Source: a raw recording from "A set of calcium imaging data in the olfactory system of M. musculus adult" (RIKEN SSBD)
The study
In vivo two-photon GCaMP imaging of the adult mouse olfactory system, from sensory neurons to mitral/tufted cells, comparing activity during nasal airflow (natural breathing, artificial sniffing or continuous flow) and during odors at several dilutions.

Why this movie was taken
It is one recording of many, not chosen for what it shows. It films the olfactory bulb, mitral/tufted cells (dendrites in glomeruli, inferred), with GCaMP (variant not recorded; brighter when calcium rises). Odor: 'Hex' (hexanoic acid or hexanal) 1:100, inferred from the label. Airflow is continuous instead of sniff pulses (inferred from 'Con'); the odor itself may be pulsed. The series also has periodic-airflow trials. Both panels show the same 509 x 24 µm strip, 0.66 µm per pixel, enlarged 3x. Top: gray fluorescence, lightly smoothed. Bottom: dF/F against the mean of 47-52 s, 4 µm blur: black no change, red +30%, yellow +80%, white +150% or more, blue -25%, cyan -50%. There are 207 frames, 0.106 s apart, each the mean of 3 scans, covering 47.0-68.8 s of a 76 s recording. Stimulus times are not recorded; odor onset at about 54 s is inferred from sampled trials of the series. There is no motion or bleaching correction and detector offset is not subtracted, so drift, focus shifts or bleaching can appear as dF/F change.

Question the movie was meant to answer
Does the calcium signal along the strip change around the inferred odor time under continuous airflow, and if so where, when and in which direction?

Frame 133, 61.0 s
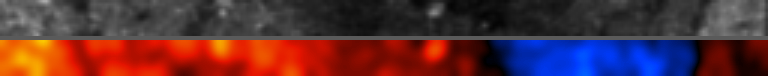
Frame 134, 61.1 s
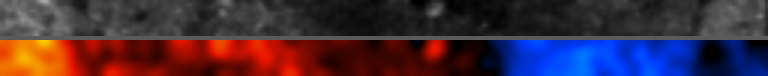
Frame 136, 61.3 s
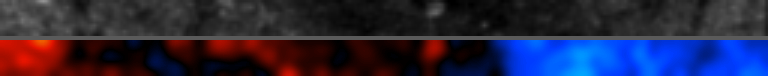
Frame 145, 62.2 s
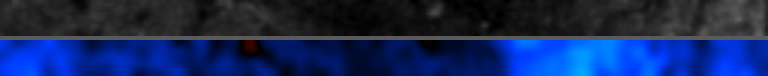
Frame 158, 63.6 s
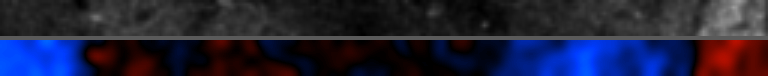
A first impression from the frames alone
Lasting post-odor decrease falls on the moderate responders and largely spares the strongest one. Seen: the long half, which rose to about 200%, returns to near its mean, while the far tip (peaks near 120%) goes about 25% below and the neighbour's core about 35% below for seconds, with sharp territory borders and partial recovery by 68.8 s. A strand in the far tip fades after odor and reappears in the same place as the signal recovers. Established: glomeruli excited by an odor can be suppressed for seconds afterwards. Inference: here the decrease does not scale with a territory's own excitation, so lateral inhibition from the strongly driven glomeruli, or loss of differing tonic activity, is more likely than simple response-proportional fatigue. Detector offset and unequal baseline activity could distort the comparison.

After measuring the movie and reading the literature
After-odor dimming varies by glomerulus and airflow
After a smell ends under steady airflow, two of four patches of the mouse smell centre stay dimmer than before for seconds while the most strongly excited patch returns close to its resting level, and a different set of patches dims when the air comes in sniffs.

Not tested, and needed for any claim of cause: blank odor, dilutions, sensory axons, blocked inhibition, a calcium-independent dye. None was available, and everything here comes from four trials of one field and one odor.

What is seen is firm. Under continuous airflow, in 2 of 2 trials, the odor lifts a long territory about fivefold, the left tip 2.5-fold, and the neighbour and right end under twofold. When odor ends, the neighbour's core falls 52-54% and the left tip 45% below their earlier level, while the long half falls 3-17% and the right end dips only briefly. Pre-odor wandering is 2-8%, so the two deep decreases are far outside noise, while the two shallow ones are close to it. In the second trial the long half later rises above baseline by up to 28%. Borders are sharp, movement is under 0.1 um, and offset correction does not reorder the left tip, core and long half. The strand in the left tip fades and returns in place.

Periodic-airflow trials repeat only part: 2 of 2 show the left tip (-52%) and right end (-30%) falling, and 0 of 2 show the neighbour's mean falling. In the left tip the sniff-locked rhythm itself shrinks by about 87% and partly returns, and it shrinks relative to the mean as well. This needs no offset, so ongoing airflow-linked activity is truly lost there.

Three measurements hold back a wider claim. The long half's bigger rhythm after odor mostly scales with its raised mean. The neighbour reaches a similar floor in both airflow modes; under sniffs only its peaks rise, as residual odor could cause. And leaving out the long half, columns with more excitation fall somewhat more (rho -0.39), as adaptation would predict.

So the first reader was right that depth does not simply follow a territory's own excitation, and loss of differing tonic activity is supported. The preference for lateral inhibition over adaptation is not established. The right end's decrease with hardly any net excitation favours inhibition or reduced input; the neighbour's raised sniff peaks beside a still-active long half speak against simple inhibition from it. Adaptation in the nose, with residual odor masking it in the most sensitive territory, remains equally open.

The nearest paper opened, PMC8059884, already describes suppression below baseline with reduced input, and PMC13116878 uneven airflow-supported basal activity. What remains is a new case: seconds-long, territory-specific loss after odor, differing between airflow modes. The likely source paper could not be opened and may show it.

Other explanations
1. Lateral inhibition from the long half (20% as main cause; untested). For: the right end's mean is almost unchanged by odor under periodic flow (+4%, -2%), its sniff modulation falls from about 0.145 to 0.044 with reversed phase during odor, then its mean falls about 30%. Against: under periodic flow the long half stays raised after odor, yet the adjacent neighbour's sniff peaks rise.
2. Adaptation of sensory neurons, which also carry airflow signals (30% as main cause; untested). For: left-tip sniff-locked signal disappears and recovers over seconds. Against a response-proportional form: the strongest territory falls least. Leaving the long half out, columns with more excitation do fall more, weakly (rho -0.39), which fits adaptation.
3. Residual odor masks a decrease in the most sensitive territory (30%, can coexist with 2). For: long half and neighbour sniff peaks stay raised after odor in 2 of 2 periodic trials, long half phase-shifted 45-60 degrees. Against: long half dips slightly first in 2 of 2 continuous trials.
4. Unequal tonic activity or indicator floor alone (15%). For: left tip and neighbour reach similar floors in both airflow modes although baselines differ. Against: the right end has the highest baseline but only a brief or moderate dip.
5. Offset, focus, motion, bleaching (under 3%). Against: sharp borders, recovery, offset-free amplitude loss, equal thirds, stable texture.
Percentages overlap where causes can coexist.

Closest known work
Nearest, opened in passages: PMC8059884, mitral/tufted glomeruli with calcium falling below baseline, nearly always with reduced glutamate, which it suggests may be sensory adaptation, receptor inhibition or less external tufted drive. Same: suppression of ongoing glomerular activity. Different: suppression was scored from odor onset to 0.5 s after offset; no comparison of continuous and sniffed air in the passages read.
PMC13116878 (opened in passages): glomerulus-specific basal activity supported partly by airflow, allowing decreases. Different: no seconds-long loss after a short odor in those passages.
PMC11908152 (opened in passages): stronger excitation goes with stronger suppression in other mitral/tufted glomeruli. Different: no post-odor comparison seen.
PMC3610170 (opened in passages): sniff-dependent responses, habituation, offset responses from sniff bursts.
PMC6397952, PMC7335155, PMC8127944, PMC6175855: opened in passages, not this result. PMC4219419, PMC8474650: opened, search words gave no match, not evidence of absence. PMC4585128, PMC4801895: abstract openings only.
Left as new: the timing after odor and its dependence on territory and airflow in one field.

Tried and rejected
Rejected: detector offset, motion and focus, bleaching, proportionality to own excitation as a single rule, periodic sniff modulation as predictor of continuous depth (rho -0.02).
Withdrawn from my first draft: that the long half's airflow signal is specifically doubled (it scales with the mean), and that the neighbour switches from deep suppression to none (its floor is similar in both modes).
Averaging and excerpting: spatial averaging cannot give sharp borders or the same depth in all thirds; the 0.1 s frame averaging only slightly weakens a 0.6 s rhythm, equally before and after. Time-averaging does hide the neighbour's similar floor, as stated. The excerpt ends at 68.8 s, so full recovery is not seen; paired trials start at similar baselines (0.151 and 0.149 left tip; 0.189 and 0.177 core).
Under continuous flow 1.66-1.67 Hz modulation appears only during odor, so the odor is probably pulsed there (inferred).

